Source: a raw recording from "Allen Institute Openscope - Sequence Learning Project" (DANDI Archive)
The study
Head-fixed mice on a running wheel passively watch three 2 s greyscale natural movie clips (A, B, C) while a multi-plane two-photon microscope images four visual cortical areas at two depths each, before, during and after training on the fixed sequence A-B-C. The study asks whether cortical neurons come to predict a learned sequence.

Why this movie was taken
It is one excerpt of many recordings, not chosen for what it shows, and may be uneventful. It comes from a training session (repeats 222-232 of 500, 22 min in; one earlier training session on record). Awake female mouse 687158, 128 days old, Cux2-CreERT2;Camk2a-tTA;Ai93: GCaMP6f in upper-layer excitatory neurons brightens when a cell fires. Primary visual cortex, 269 µm deep, single plane. Left: fluorescence, fixed contrast. Right: same field as dF/F against each pixel's median in this clip, 0% black to +29% white, more smoothed; flickering speckle is noise. Pixels 1.21 µm. 142 frames, 0 to 59.32 s, about 0.42 s apart, each averaging 4 raw frames; motion-corrected by the authors. The clip opens during C; then A starts at 0.8 s, B 2.8, C 4.8, repeating about every 6 s, to a last C at 58.8 s. Running speed is 0 cm/s throughout. The view may be rotated or mirrored.

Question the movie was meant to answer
Which cells, if any, change in fluorescence, when, and is there any relation to the clips or their order?

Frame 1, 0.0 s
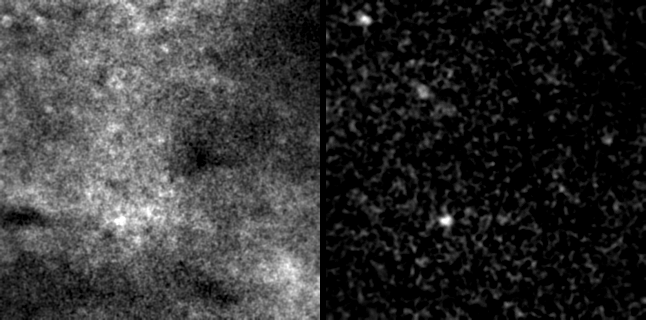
Excitatory neurons of upper-layer mouse visual cortex, probably deep layer 2/3 at this depth, sit here in a dense felt of their own dendrites and axons. Visual drive reaches them from layer 4 and from neighbouring cells, while higher areas send feedback that could carry expectation. When a neuron spikes, calcium enters through voltage-gated channels and binds GCaMP6f; the indicator brightens quickly and fades over several hundred milliseconds, so a burst can outlast one 0.42 s frame and single spikes may be missed. Labelled neuropil supplies most of the diffuse baseline glow, a few somata show as brighter spots or faint rings, and the dark gaps are probably blood vessels or their shadows.

The experiment asks whether cells follow particular clips or come to anticipate the next one in A-B-C. The mouse is stationary, so running cannot account for changes here.

At this moment, late in C, activity is sparse. Two compact, soma-sized sites stand well above their own medians, the stronger coinciding with a bright spot in the baseline image, and a third is weakly raised. These cells have probably fired recently, but their onset precedes the clip, and one frame cannot separate a response to C from spontaneous firing. The rest of the population shows nothing above noise.

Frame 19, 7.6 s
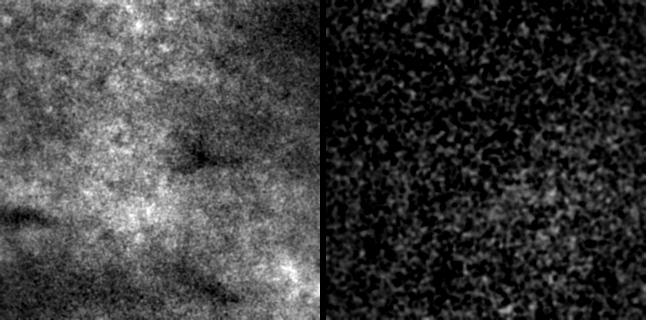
Firing stays sparse and passes from cell to cell, with a fuller group in the middle of C. Of the two neurons bright at 0.0 s, the lower one is at background by 0.8 s, but the one in the upper-left corner brightens again as A begins at 0.8 s and fades only at 1.3 s, so it probably fired a second burst across the C-to-A change. Two other somata flash for one frame at 0.4 s. About 0.5 s into A, a different soma above the dark central gap is strongly raised, and it is gone by 1.7 s, as expected when GCaMP6f releases calcium after a short burst. B brings only weak, brief responses. From 5.5 to 6.3 s, in the middle of the next C, at least four soma-sized sites brighten together, above and to the right of the gap and toward the lower right.

The first late-C cells are not clearly active at 6.3 s, and the A cell is silent at 7.6 s, 0.8 s into the next A. Single cells therefore do not respond on every repeat, which does not exclude an occasional clip response.

The present broad rise of 2 to 4%, strongest toward the lower right, lacks a distinct soma. It is possibly shared input to neuropil.

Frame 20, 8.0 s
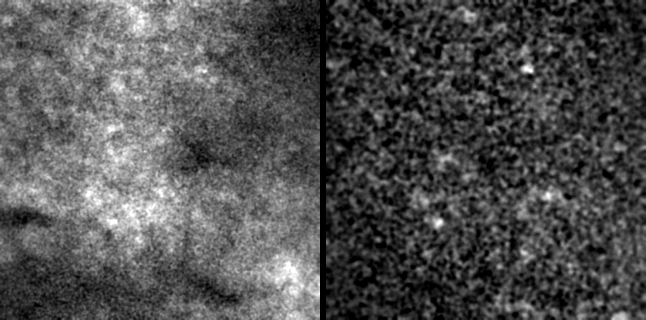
A broad volley reaches the neuropil 1.2 s into A, and a few neurons brighten with it. The felt climbs from about 2% to 6% above its median in one 0.42 s step, nearly equally in every part of the field, the largest swing so far. Shared visual input or a change in arousal arriving in many dendrites and axons could do this. The vessel-like gaps and the fixed bright landmarks stay in register and the fine texture is as well matched as in other frames, so nothing shows that the tissue moved through the plane, although a very small axial shift cannot be excluded.

Two compact soma-sized sites rise sharply above this lift, one above and one below and to the left of the central dark gap. Both match small bright spots in the fluorescence image, so these are probably neurons that have just burst. The lower one lies about 11 µm from the cell bright at 0.0 s and is a separate neighbour. A third site sharpens within the lower-right rise, so part of that rise may be somatic.

A smaller lift, 2 to 3%, came at the same phase of the previous A (2.1 s). That hints at clip-driven neuropil, but two repeats cannot establish it.

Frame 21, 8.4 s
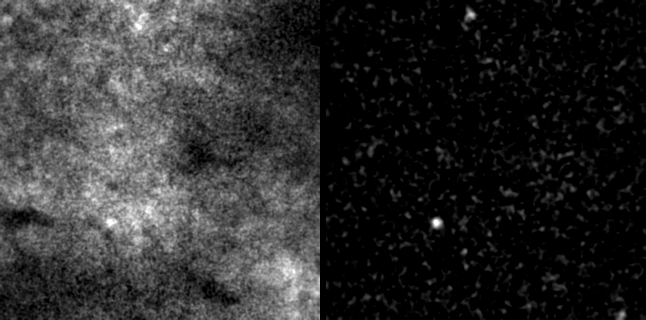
One neuron carries on firing while the shared rise collapses, 1.6 s into A. The soma below and to the left of the central dark gap now stands out more sharply from its surroundings, and it matches a bright spot in the fluorescence image. Because GCaMP6f fades over several hundred milliseconds, holding its signal through a second frame suggests that more spikes followed the first, probably a sustained burst. A site at the top edge, only faint at 8.0 s, also strengthens, as a soma or perhaps a nearby process.

The surrounding felt drops from 6% above its median to about 2% below it in one 0.42 s step, evenly across the field. A brief, synchronous volley that has ended would fall in this way, and so would a rapid drop in arousal. The gaps and landmarks do not change with it, so movement out of the plane is not needed to explain it, though it cannot be fully excluded. The upper and lower-right sites vanish in the same step, as one-frame transients.

The persistent cell was not raised in the previous A, so it does not respond on every repeat.

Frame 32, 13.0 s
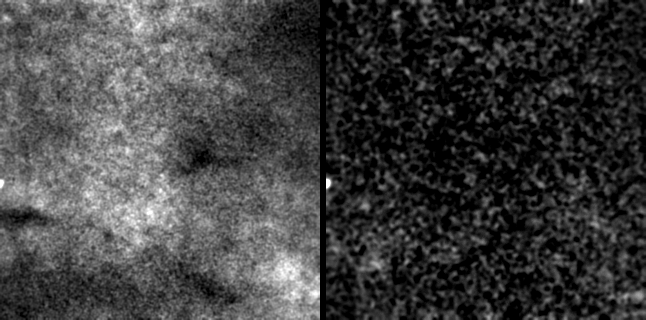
A new neuron fires strongly around the change from C to A, while the earlier ones fall silent. The cell below and to the left of the central dark gap is back at background by 9.3 s, as expected once its burst ends and GCaMP6f releases calcium. B and C then bring only faint, brief flecks. A compact, soma-sized site cut by the left field edge is unraised at 12.6 s but saturates the dF/F scale at 13.0 s and stands out in raw fluorescence; the vessel-like gaps hold still, so tissue shift is unlikely to explain it. Its onset falls between the last 0.2 s of C and 0.2 s into A, still too coarse to separate a late-C response, an A-onset response, anticipation or spontaneous firing.

The two cells active at 0.0 s are not clearly raised at 12.2 s, a similar phase of C, so neither responds to C on every repeat.

The felt rises about 2% at 10.1 s, 1.3 s into B, falls to about 3% below its median at 11.8 s in mid C, and is 3% above it again now. The previous B also brought a rise at 4.2 s, so its swings may follow the clips.

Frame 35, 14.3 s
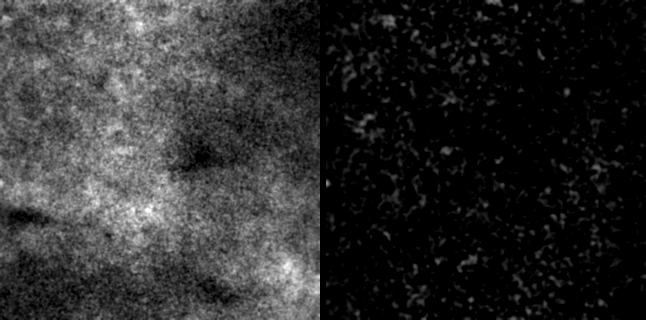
The neuron at the left edge stops bursting but does not fall fully silent, and no other cell takes over. Its signal halves between 13.0 and 13.5 s, 0.7 s into A, and it then holds a modest rise of about 12% at 14.3 s. GCaMP6f losing calcium after a brief burst would explain the first drop; the later plateau suggests a few further spikes, though a cell cut by the edge is measured poorly.

The surrounding felt falls from 3% above its median at 13.0 s to about 1% below it at 13.5 s and 2% below at 14.3 s, while the gaps stay in place. Ebbing neuropil activity is the simplest reading. It also sank below median late in the two previous As, so this dip may belong to that part of the clip.

The neuron that burst 1.2 to 1.6 s into the previous A shows no comparable response at this matching phase. That argues against a response to A on every repeat, but a single repeat cannot exclude an occasional one. A faint spot left of the gap persists from 13.9 s, too weak to call firing.

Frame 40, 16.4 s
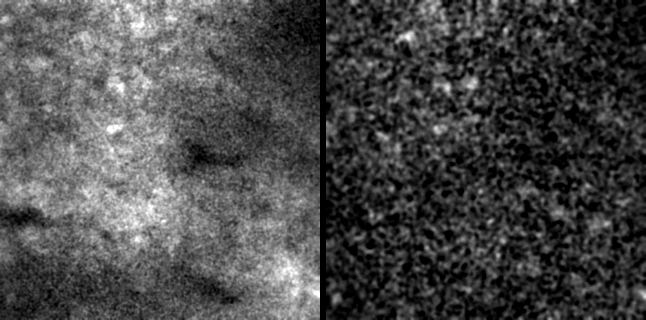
A small group of neighbouring neurons becomes active during B, after a quiet change from A to B. No distinct soma is raised through 15.1 s. At 15.6 s, 0.8 s into B, two close sites above and to the left of the central gap brighten modestly. By 16.0 s a soma-sized spot between them saturates the dF/F scale and stands out in raw fluorescence, so this cell has probably burst. It sits where a cell flashed at 0.4 s, late in C, so it is probably the same neuron firing in a different clip. Its weak flanks could be neighbouring cells, or its own dendrites. The vessel-like gaps do not move enough to carry one soma across these positions.

By 16.4 s the central spot has dropped sharply, while the flanking site and a spot nearer the top are modestly raised. The felt lifts broadly to about 5% above its median, most in the upper-left quarter where these cells lie, possibly from shared neuropil input. It also rose by 2 to 3% at 1.3 to 1.4 s into both earlier Bs (4.2 and 10.1 s), so a neuropil response to this part of B is becoming plausible, although the cells do not repeat with it.

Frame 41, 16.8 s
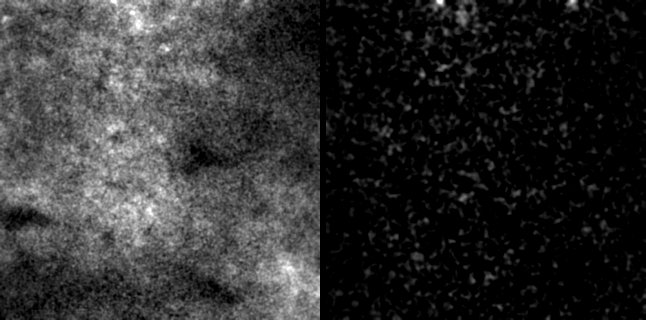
The burst of activity late in B ends abruptly at the switch from B to C. The felt falls from about 5% above its median to 1 or 2% below it in one 0.42 s step, least in the upper-left quarter, and the group of neighbouring cells active during B dims with it. Neuropil input that stops together, with GCaMP6f losing calcium, is enough to explain this. The vessel-like gaps and bright landmarks stay within a fraction of a micrometre and the texture of the felt is as well matched as between any two frames, so movement through the plane is not shown; a very small shift cannot be ruled out, since zero running speed does not exclude a postural movement.

Two compact sites at the top edge rise sharply against this fall. Because the general level is dropping, they are probably neurons starting to fire, though both are cut by the field border and are measured poorly. One frame at the switch cannot separate a response to C from late B activity or anticipation of C. A similar fall came at 5.0 s, early in the first full C, but not at 10.9 s.

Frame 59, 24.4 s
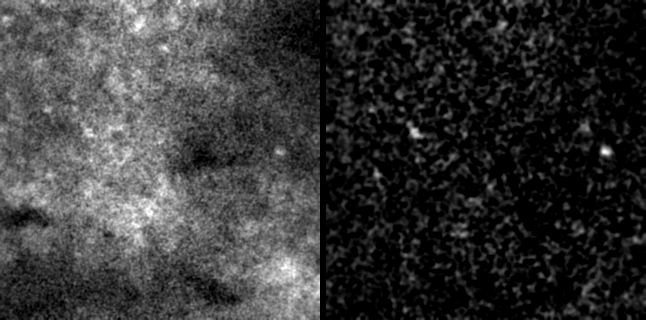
Firing rotates among neurons through C, A and B, but one left-side cell fires near the B-to-C change in two repeats running. That soma saturates the dF/F scale at 17.2 and 17.7 s, 0.4 to 0.9 s into C, then again from 22.7 to 23.6 s, from the end of B to 0.8 s into the next C. The spots coincide to about 1 µm, so this is the same neuron. A response near C onset is possible, but it was not clearly raised around the two earlier switches, and starting before C once and after it once fits neither strict anticipation nor a fixed C response.

Other cells fire once. A neuron near the top saturates late in C at 18.5 s together with one toward the lower right, another toward the lower right at 21.5 s in B, and one at the right edge at 22.3 s. In late A, at 20.2 s, one upper-left cell and one near the right edge brighten. At 24.4 s, 1.6 s into C, a soma-sized cell right of the central gap has probably just burst, with a weaker one left of the gap.

The felt stays 1 to 3% below its median through late A and into B, then rises about 3% by the end of B. Its dip late in A has now come in every repeat, as expected if shared input follows the clip.

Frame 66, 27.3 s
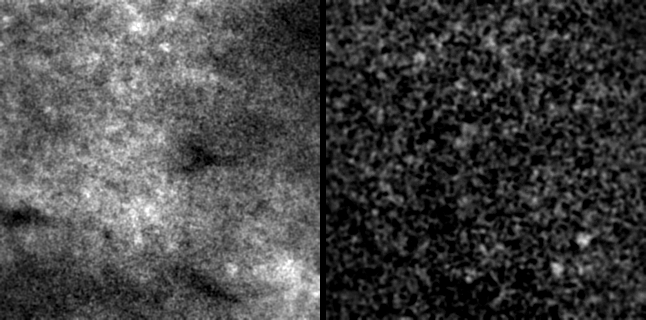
Several neurons fire during A in two separate groups. The two late-C cells are at background by 24.8 s, as A begins, so they were not at the start of sustained firing. At 25.2 s, 0.4 s into A, a few sites toward the lower right brighten with one in the upper left, then fade by 26.1 s. At that point, 1.3 s into A, three soma-sized cells above and to the left of the central gap stand out sharply in raw fluorescence too, with a weaker one below, so these are probably bursts. The leftmost is the same neuron that fired across the last two B-to-C changes, so it is not selective for C. It stays bright at 26.5 s, consistent with further spikes, while the others collapse. All are gone by 26.9 s.

The felt falls from 2% above its median to nearly 2% below it at 26.5 s, repeating the late-A dip of every earlier repeat.

No such group of cells appeared at 14.3 s, 1.5 s into A, so coincidence or shared excitability remains as plausible as a clip response. Two lower-right sites brighten modestly now, early in B, as the felt rises about 4%. That region has risen during all three clips, which argues against selectivity for any one.

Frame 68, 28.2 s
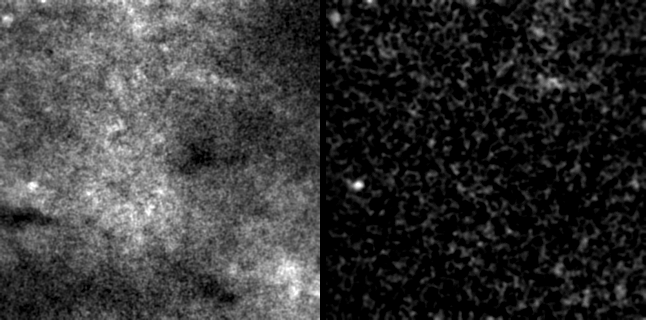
Firing passes quickly among neurons through the middle of B, and only one cell clearly carries on. At 27.8 s, 1.0 s into B, six soma-sized sites are raised at once, the fullest moment so far. One above and slightly right of the central gap saturates and stands out in raw fluorescence, so it has probably burst. The two lower-right cells persist from the previous frame, which supports real transients there, and weaker sites appear near the left edge and below-left of the gap. By 28.2 s the left cell, just above the left vessel-like gap, is brighter and more compact, consistent with further spikes; another soma-sized site brightens in the upper-left corner.

The other cells collapse in that last step, as expected when short bursts end and GCaMP6f releases calcium, the upper one leaving only a diffuse patch beside it that may be a neighbouring cell. The felt falls only from about 2% to 1% above its median and the gaps stay in place, so no tissue movement is needed to explain the losses. Neuropil has now risen during the middle or end of most Bs, but this mixed sequence of cells shows no clear locking to B or anticipation of C.

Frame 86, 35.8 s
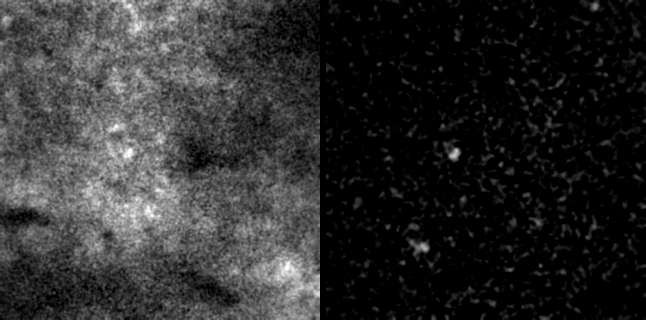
Firing is again handed from cell to cell, first above and around the gap and then among neurons just left of it. At 28.6 s, late in B, a soma up and right of the central gap brightens, about 20 µm from the one at 27.8 s, and the left-side cell of earlier B-to-C changes is weakly raised. At 31.1 s, 0.3 s into A, five sites brighten together, one of them cut by the top edge. From 32.0 to 33.2 s, late A into B, one bright cell left of the gap holds a rise of 10 to 20% in raw fluorescence, a more sustained response than most.

The strongest event follows in B. A soma beside the central gap saturates from 33.7 s, 0.9 s into B, peaks at 34.1 s and is still bright at 34.5 s, so it probably fired through several hundred milliseconds; a residue remains at 34.9 s. At 35.3 s, 0.5 s into C, a third soma left of the gap has probably burst, with weaker cells elsewhere, and it persists at 35.8 s.

The felt lies 1 to 3% below its median from late C through A and early B and rises only at 34.1 s, so it varies between repeats, but its late-A low recurs. No cell here yet repeats with a clip.

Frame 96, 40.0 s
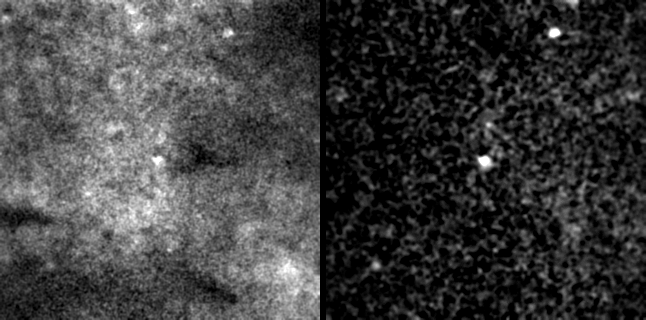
A neuron beside the central gap fires midway through B for the second repeat running. It begins to rise at 39.5 s and saturates dF/F at 40.0 s, 1.2 s into B, in the same place, to about 1 µm, as the cell that peaked 1.3 s into the previous B. This is the same neuron at nearly the same phase, so a response to that part of B is possible, although it did not burst in the earlier Bs. A second cell near the top rises over the same two frames and also saturates.

Other firing is brief. At 37.0 s, 0.2 s into A, a soma near the left edge and a sharper one near the right edge brighten; the right-hand one also rose in A at 20.2 and 31.1 s, so it tends to fire in A but at different phases. A cell above the gap flashes at 37.4 s and a site toward the lower right is raised at 37.9 to 38.3 s.

The felt rises about 2% around C to A, falls 2% below median late in A as in every repeat, then rises again in B, mostly on the right. Its B rises have come in most repeats at 1.0 to 1.6 s, which favours shared visual input over drift.

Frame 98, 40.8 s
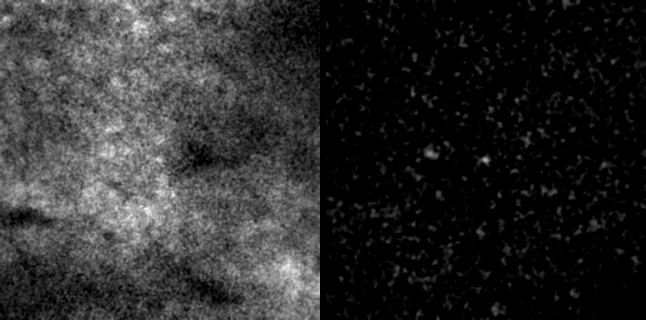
The two neurons that burst in mid-B are falling silent as B gives way to C, and only one other cell fires briefly in their wake. The cell near the top is close to background by 40.4 s, while the one beside the central gap keeps a residue through 40.8 s, as expected if GCaMP6f is still losing calcium or a few late spikes slow its fall. Farther left, a compact site brightens at 40.4 s, 1.6 s into B, then weakens and spreads. It is probably a short somatic burst, although it barely stands out in raw fluorescence.

The felt drops from about 1% above its median to nearly 3% below it in the last step, evenly across the field, at the B-to-C switch, as it did at 16.8 s. Neuropil activity falling after its B rise could do this, and the vessel-like gaps and landmarks do not shift with it. Similar falls near this switch have come in several repeats, though half a second early or late in some, so they probably reflect the end of the B response more than the switch itself. No cell shows a clear rise at C onset.

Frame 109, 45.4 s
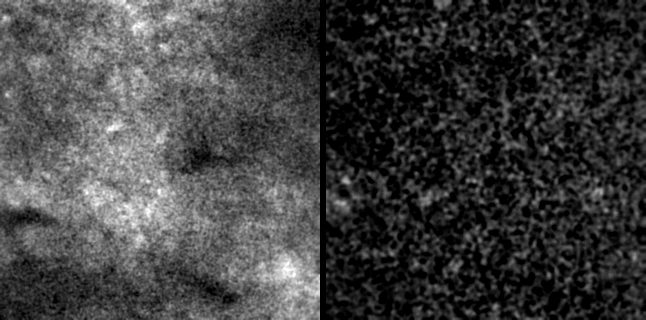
A group of neurons fires together late in A, and the neuropil then swings up into B. At 44.2 s, 1.4 s into A, a cell near the top and one on the left, already faint at 43.8 s, both saturate dF/F and stand out in raw fluorescence, while two weaker cells join them and the bright cell left of the gap rises as well. These are probably bursts. Only the top cell leaves a residue at 44.6 s, and it is gone by 45.4 s. A group of different cells also fired at this phase at 26.1 s, when the top site was weakly raised, so a weak link to late A is possible; the left cell also fired in C at 24.0 s.

Elsewhere firing is sparse. Both residual B-active cells fade during early C, and compact sites near the left and bottom edges brighten at 42.5 s and are not sustained at 42.9 s.

The felt lies 2 to 4% below its median through C, touches it at the change to A, sinks to about 4% below late in A, then climbs to 3% above by 0.6 s into B. Late A has been low in all eight repeats so far, whatever single cells do, so shared clip-driven input is a better explanation than chance. Two sites above the left gap are now modestly raised.

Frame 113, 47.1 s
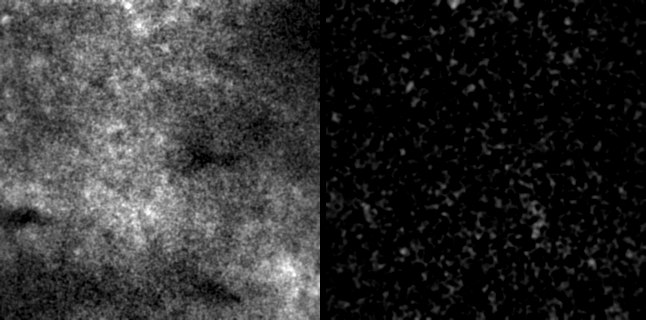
Two neurons near the top edge fire together as B gives way to C, the strongest somatic event of this interval. The pair of sites above the left gap persists at 45.9 s, then fades, so their rise was probably a real, short transient. At 45.9 s the cell near the top that burst in the previous B is weakly raised, 1.1 s into this B, while the one beside the central gap is silent. At 46.3 s another small site near the left gap brightens for one frame. By 46.7 s the two top cells, about 40 µm apart, saturate dF/F and stand out in raw fluorescence. These are probably bursts. A weaker site farther left is the neuron that fired around the B-to-C change at 17.2, 22.7 and, faintly, 28.6 s, so its link to this part of the sequence gains some support, though it missed other repeats and also burst in A.

By 47.1 s, 0.3 s into C, only residues remain near the top. The felt falls from 3% above its median to 1% below it while the gaps hold their place, so ebbing activity and GCaMP6f decay are enough to explain the loss. The top-edge sites of 16.8 s were at other positions, so those are not a recurrence. The felt's repeated fall after late B is compatible with a response to B ending.

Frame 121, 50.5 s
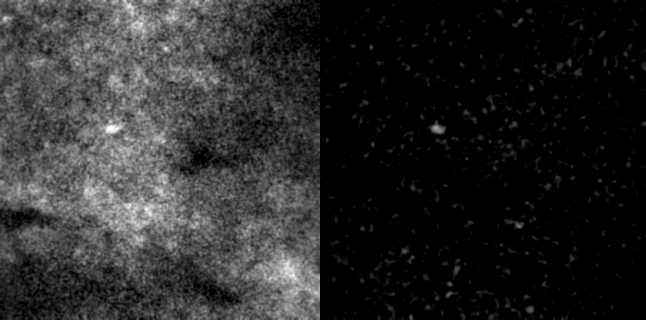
Firing passes between neurons through late C and into A, with two strong bursts before the switch. None of the cells involved is clearly raised at 47.5 s. A cell above-left of the gap fires at 48.0 s, 1.2 s into C, where one fired at nearly the same phase at 5.9 s. At 48.4 s one soma just left of the central gap and another below-right of it saturate dF/F and stand out in raw fluorescence. The first is the neuron that burst in mid-B at 34.1 and 40.0 s, so it is not confined to B. Both lie about 90 µm from the cells active at this phase at 24.4 s, so nothing there recurs. The second leaves a shrinking residue at 48.8 s, as GCaMP6f decay would. A small site near the top, also active at 26.1 s, appears as A begins; at 49.2 s a neighbour about 14 µm away brightens instead, and a cell well below-left of the gap bursts. These are gone by 50.1 s.

The felt again peaks around C to A, then falls to nearly 4% below its median by 50.5 s, late in A, as in every earlier repeat. The bright cell left of the gap rises about 20% against that fall, probably firing, as it did late in A at 32.0 and 44.2 s, though it has also risen in C.

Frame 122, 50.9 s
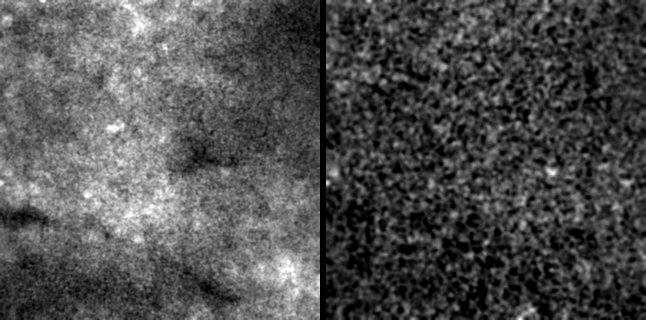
The surrounding neuropil brightens almost everywhere as A gives way to B, while somatic firing stays sparse. Its dF/F climbs from nearly 4% below median to about 6% above it in one 0.42 s step, the largest swing so far, slightly more in the upper field than the lower left. Shared input or arousal could do this. The frame is labelled 0.1 s into B but averages about 0.4 s, so an early B-driven volley cannot be excluded. Movement through the plane is not indicated, since the gaps and landmarks stay in register and the texture of the felt is unchanged, but a very small shift remains possible.

One compact site just below-right of the central gap brightens above this lift and is faintly visible in raw fluorescence, possibly a short burst. Weaker sites appear at the left and bottom edges; the left one is where the edge cell burst at 13.0 s.

The bright cell left of the gap no longer stands out in dF/F mainly because its surroundings have risen; it is still about 10% above its usual contrast in raw fluorescence, so firing at 50.5 s remains the best reading. Nothing here separates a response to B from anticipation of it.

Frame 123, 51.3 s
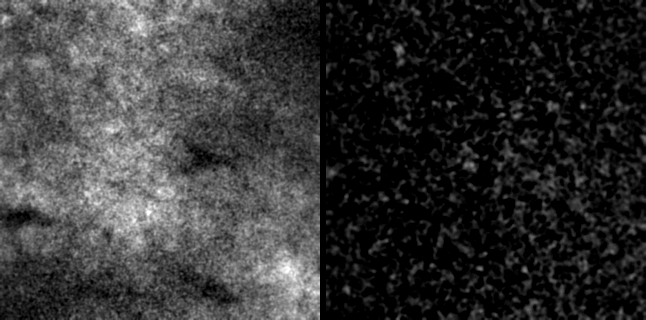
The neuropil's lift does not last. About 0.5 s into B its dF/F returns from about 6% above median to roughly its median, slightly below it on the left and about 1% above it toward the lower right. The 50.9 s lift was therefore a one-frame swing, as an input volley that came and went would leave it, with GCaMP6f losing calcium within the next frame. The felt does not fall below its baseline as it did late in A, and the gaps stay in register, so no tissue movement is needed.

No neuron clearly bursts. The site below-right of the gap is gone, consistent with a short transient, and the edge sites fade too. The bright cell left of the gap dims in raw fluorescence, probably because its firing has ended. Two weak patches, one near the top left and one just left of the gap, stand slightly above the felt but have no clear soma in raw fluorescence.

At 45.4 s, almost the same phase of B, the felt was 3% above median nearly everywhere. The first half-second of B thus has no reliable neuropil level, unlike the dip late in A, which has recurred in each repeat.

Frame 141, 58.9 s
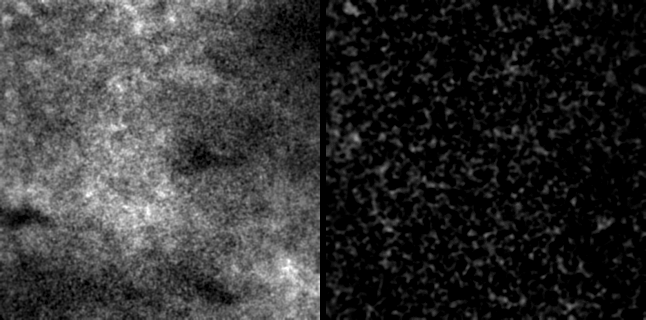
Firing keeps passing from cell to cell, but one B cell returns. From 53.4 to 53.9 s, 0.6 to 1.1 s into C, a neuron just above the left gap brightens until it saturates dF/F and stands out in raw fluorescence. It has probably burst, since it brightens as the felt sinks. It lies about 9 µm from the cell active at 28.2 s and may be its neighbour. A weaker site above the central gap is raised too and appears in nearly the same place at 55.1 s, 0.3 s into A, possibly one cell firing again.

At 56.0 to 56.4 s, late in A, a cell below-left of the central gap bursts. It is about 45 µm from the one bright at that phase at 8.4 s, so it is a different neuron. At 57.6 s, 0.8 s into B, the cell near the top right saturates; it is the neuron that burst 1.2 s into B at 40.0 s and rose weakly in B at 45.9 s. Three Bs make a preference for that clip plausible, but it skips the others. A few weaker sites follow late in B; at 58.9 s all are quiet.

The felt rises about 2% after the change to A, falls 4% below median late in A, and climbs to 3% above by late B. The late-A dip has now come in all ten repeats, so shared clip-driven input is likely.

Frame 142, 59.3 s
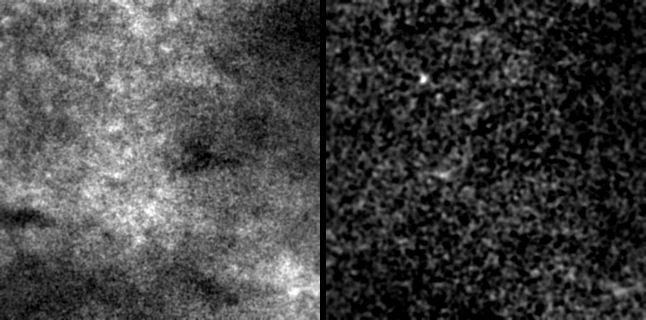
One neuron probably fires as the last C gets under way, while the surrounding felt recovers. At 59.3 s, 0.5 s into C, a compact site above and to the left of the central gap saturates dF/F from background in one 0.42 s step. Raw fluorescence shows only a small spot there, so a small soma or a process cut in cross-section are both possible, and with no later frame its decay cannot be checked. The same site rose more weakly early in C at 17.2 and 53.4 s, so it may prefer that moment, though most Cs lacked a clear response. A weaker, elongated streak left of the gap looks more like a process.

The felt climbs from its median to 3 or 4% above it across the whole field. Returning neuropil input could do this; the gaps and landmarks do not move with it.

Across the minute, bursts passed among scattered cells during all three clips and single cells failed on most repeats. Yet the neuropil dipped late in A in all ten and usually rose in the middle of B, and several cells returned at their preferred phase more often than chance. The activity is therefore partly linked to the clips. Anticipation is not shown, because the order never changes here.

